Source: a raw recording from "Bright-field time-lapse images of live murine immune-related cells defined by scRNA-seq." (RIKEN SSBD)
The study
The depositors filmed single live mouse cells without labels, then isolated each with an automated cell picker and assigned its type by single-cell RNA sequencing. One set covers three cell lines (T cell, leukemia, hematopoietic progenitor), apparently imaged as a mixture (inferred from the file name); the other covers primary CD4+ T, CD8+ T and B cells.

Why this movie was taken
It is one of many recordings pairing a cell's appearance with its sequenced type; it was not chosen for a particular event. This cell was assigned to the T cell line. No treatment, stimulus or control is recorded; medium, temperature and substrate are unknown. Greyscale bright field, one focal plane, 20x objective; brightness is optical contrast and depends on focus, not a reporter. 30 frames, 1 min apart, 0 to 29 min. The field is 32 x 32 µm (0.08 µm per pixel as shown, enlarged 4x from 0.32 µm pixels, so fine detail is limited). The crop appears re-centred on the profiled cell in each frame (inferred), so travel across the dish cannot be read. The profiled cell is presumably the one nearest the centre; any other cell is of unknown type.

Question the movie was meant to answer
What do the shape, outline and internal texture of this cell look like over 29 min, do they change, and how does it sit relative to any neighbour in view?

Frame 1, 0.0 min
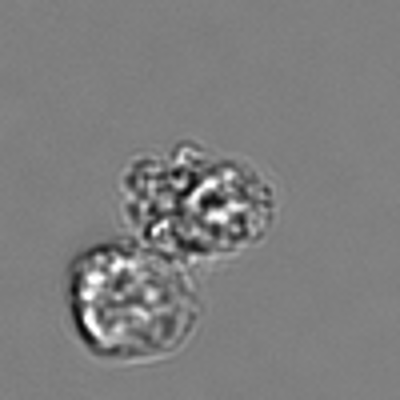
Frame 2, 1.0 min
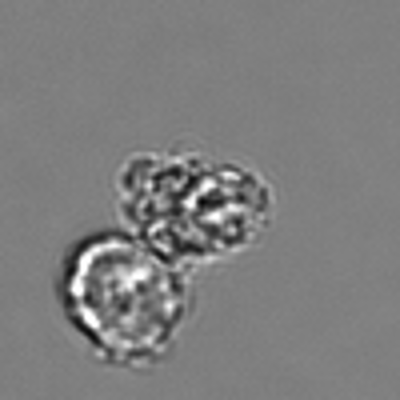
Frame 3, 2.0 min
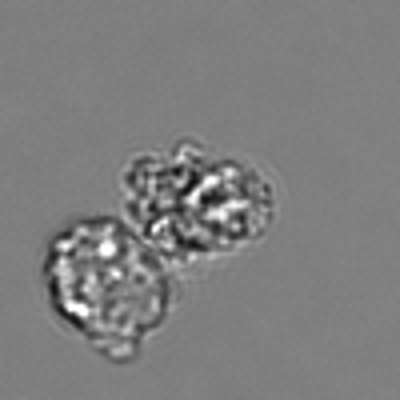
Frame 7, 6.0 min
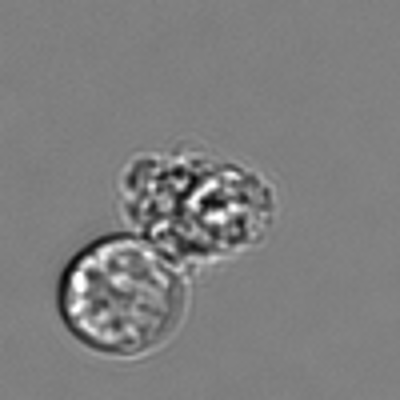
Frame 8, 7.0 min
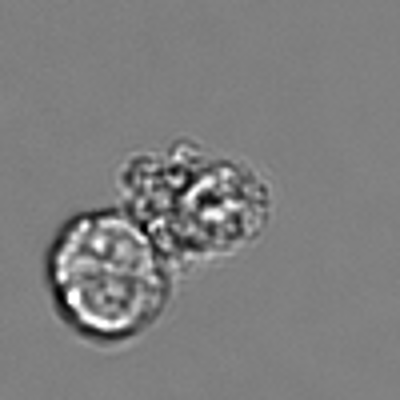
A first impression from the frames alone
The neighbour's round phases recur roughly every 7–9 min, suggesting a slow cortical cycle. Seen: the neighbour is smooth and round at about 4–6, 13–15, 21–22 and 29 min. It is angular, knobbed or scalloped between these phases. The phase centres lie near 5, 14, 21.5 and 29 min, so the gaps are about 9, 7.5 and 7.5 min. The notes describe alternation but not this near-regular spacing. Known: actomyosin cortices can be excitable and can oscillate. Inference: the cell may run a contraction–relaxation cycle of about 8 min without any recorded stimulus. Only three intervals are available, the last round phase is cut off by the movie's end, and heavy-rimmed frames (11–12 min) are hard to classify, so chance spacing is possible.

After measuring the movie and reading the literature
Clinging immune cell rounds up every eight minutes
One lively mouse blood-lineage cell stuck to a nearly motionless granular clump became smooth and round four times in half an hour, about 7 to 10 minutes apart, but this was seen in one of six cells measured and three gaps cannot prove an inner clock.

What counts against a clock comes first. One of six cells measured shows this rhythm, it gives three gaps with the last phase cut off, and it was picked out after watching the movie. The tests that could settle it, hours of fast recording, many cells with and without a contact, and perturbation, cannot be run on this dataset.

Two bodies are in view: a granular clump that changes little, presumed to be the profiled object because it is central, and a lively neighbour of unknown type attached to its lower left. The neighbour's return to a smooth sphere is real. Measured on its free side, its departure from a circle drops to about 0.1 µm or less at 4–5, 13–15, 21–22 and 29 min, and rises to 0.3–0.5 µm between, matching the images. The clump serves as a focus control: it has no cycle of its own, and correcting for it leaves the result.

The regularity is suggestive. Autocorrelation peaks at 8 min and a sine of 8.5–8.75 min takes up 54–68% of the variance; both halves give about 8 min, and no single frame carries it. Red noise and memoryless switching match it in about 0.4–2% of simulations. But the direct spacing tests are marginal, 0.045 and 0.068, correction for six cells brings the red-noise values to about 0.02–0.13, and the cell's radius and rim contrast do not cycle. Five other cells do not repeat it, one being borderline, although an imposed cycle would usually have been found. They were not attached to another body, so the contact's role is untested.

The best reading is one cell switching between a smooth state and bouts of blebbing. The main bulges point in different directions, which suits new local events more than one rotating feature. A recovery time after each bout could make a short run look regular, but that is inference. So is contraction: nothing here reports myosin, actin or calcium. Frames a minute apart could also alias a steady rhythm near 54 or 68 s.

Cropping moves the clump by under two native pixels and each frame is fitted afresh, and no frames were averaged, so processing is an unlikely cause. The side against the clump and everything out of focus are unseen.

The kind of behaviour is known. Resting human neutrophils filmed for 30 min had a slowest roundness mode averaging 8.457 min; migrating T cells cycle about every 100 s. What remains new is the large smooth-to-blebbed alternation in one contact-held cell. The record does not mention it.

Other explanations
1. Chance spacing of irregular bouts, noticed by eye, about 0.25. For: 1 of 6 cells, post-hoc choice, spacing p 0.045–0.068. Against: ACF and sine tests, both halves, dropped-frame tests.
2. Intrinsic near-periodic oscillator of about 8.5 min, 0.17. For: the same tests. Against: 0 of 5 repeats, four cycles at most, no cycle in radius or rim contrast.
3. Under-sampled fast rhythm, about 0.04. A period near 54 or 68 s filmed each 60 s would appear as about 8.5 min (arithmetic); published pulsed contractions are often 60–200 s. Against: it must stay steady to a few per cent for about 29 cycles. Not testable here.
4. Rolling about the contact that hides and shows a rough side, about 0.04. For: the fitted centre moves 0.3–2.2 µm per minute. Against: no steady sweep of the bulge in the kymograph. The side facing the clump is not measured.
5. Focus, cropping or display artefact, below 0.02: see the clump control. The heavy rim at 11–12 min may be the cell lifting off focus, but dropping those frames changes nothing.

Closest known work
PMC3072360 (opened, passages read), nearest: roundness of healthy human neutrophils every 2 s for 30 min, no recorded stimulus; slowest Fourier mode averages 8.457 min in the round 'Idling' state and 4.201 min in 'Treadmilling'. Same: spontaneous roundness change in a white cell on almost this time scale and record length. Differs: neutrophils selected for having no contact, broad-band spectra, small idling fluctuations; the slowest mode of a 30 min record is itself only 3–4 cycles. Left as new: a large smooth-to-blebbed alternation in a contact-held mouse cell.
PMC9090490 (opened, passages read): migrating cytotoxic T cells, shape cycle ~100 s in collagen; about five times faster.
PMC5904302 (opened, review, passages read): cortical oscillations of seconds to minutes, with shape oscillations of suspended fibroblasts.
PMC8982894 (opened, passages read): mouse embryo cortical waves, 80–150 s.
PMC5747518 (opened, passages read): intermittent calcium signals pause T cells; no ~8 min rounding cycle in those passages.
PMC2705188 (opened): only reference-list hits, including Paluch 2005, which was not opened.
PMC7028084 (not opened, opening of abstract only): Arp2/3 loss triggers blebbing in T cells.

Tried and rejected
Focus as cause: rejected by clump sharpness, its lack of a cycle and regression. Segmentation setting, arc choice, single frames, ambiguous 10–12 min frames and the truncated end as cause: rejected. Rim contrast and fitted radius as second oscillating signals: no cycle, which counts against the reading. A circulating bulge: no steady band at 1 min sampling. Repeat in five other movies: not found, with adequate power. Searches for Bornens-type lymphoblast oscillations and Paluch 2005 did not return those papers; they remain leads from memory. A last search was refused for quota.

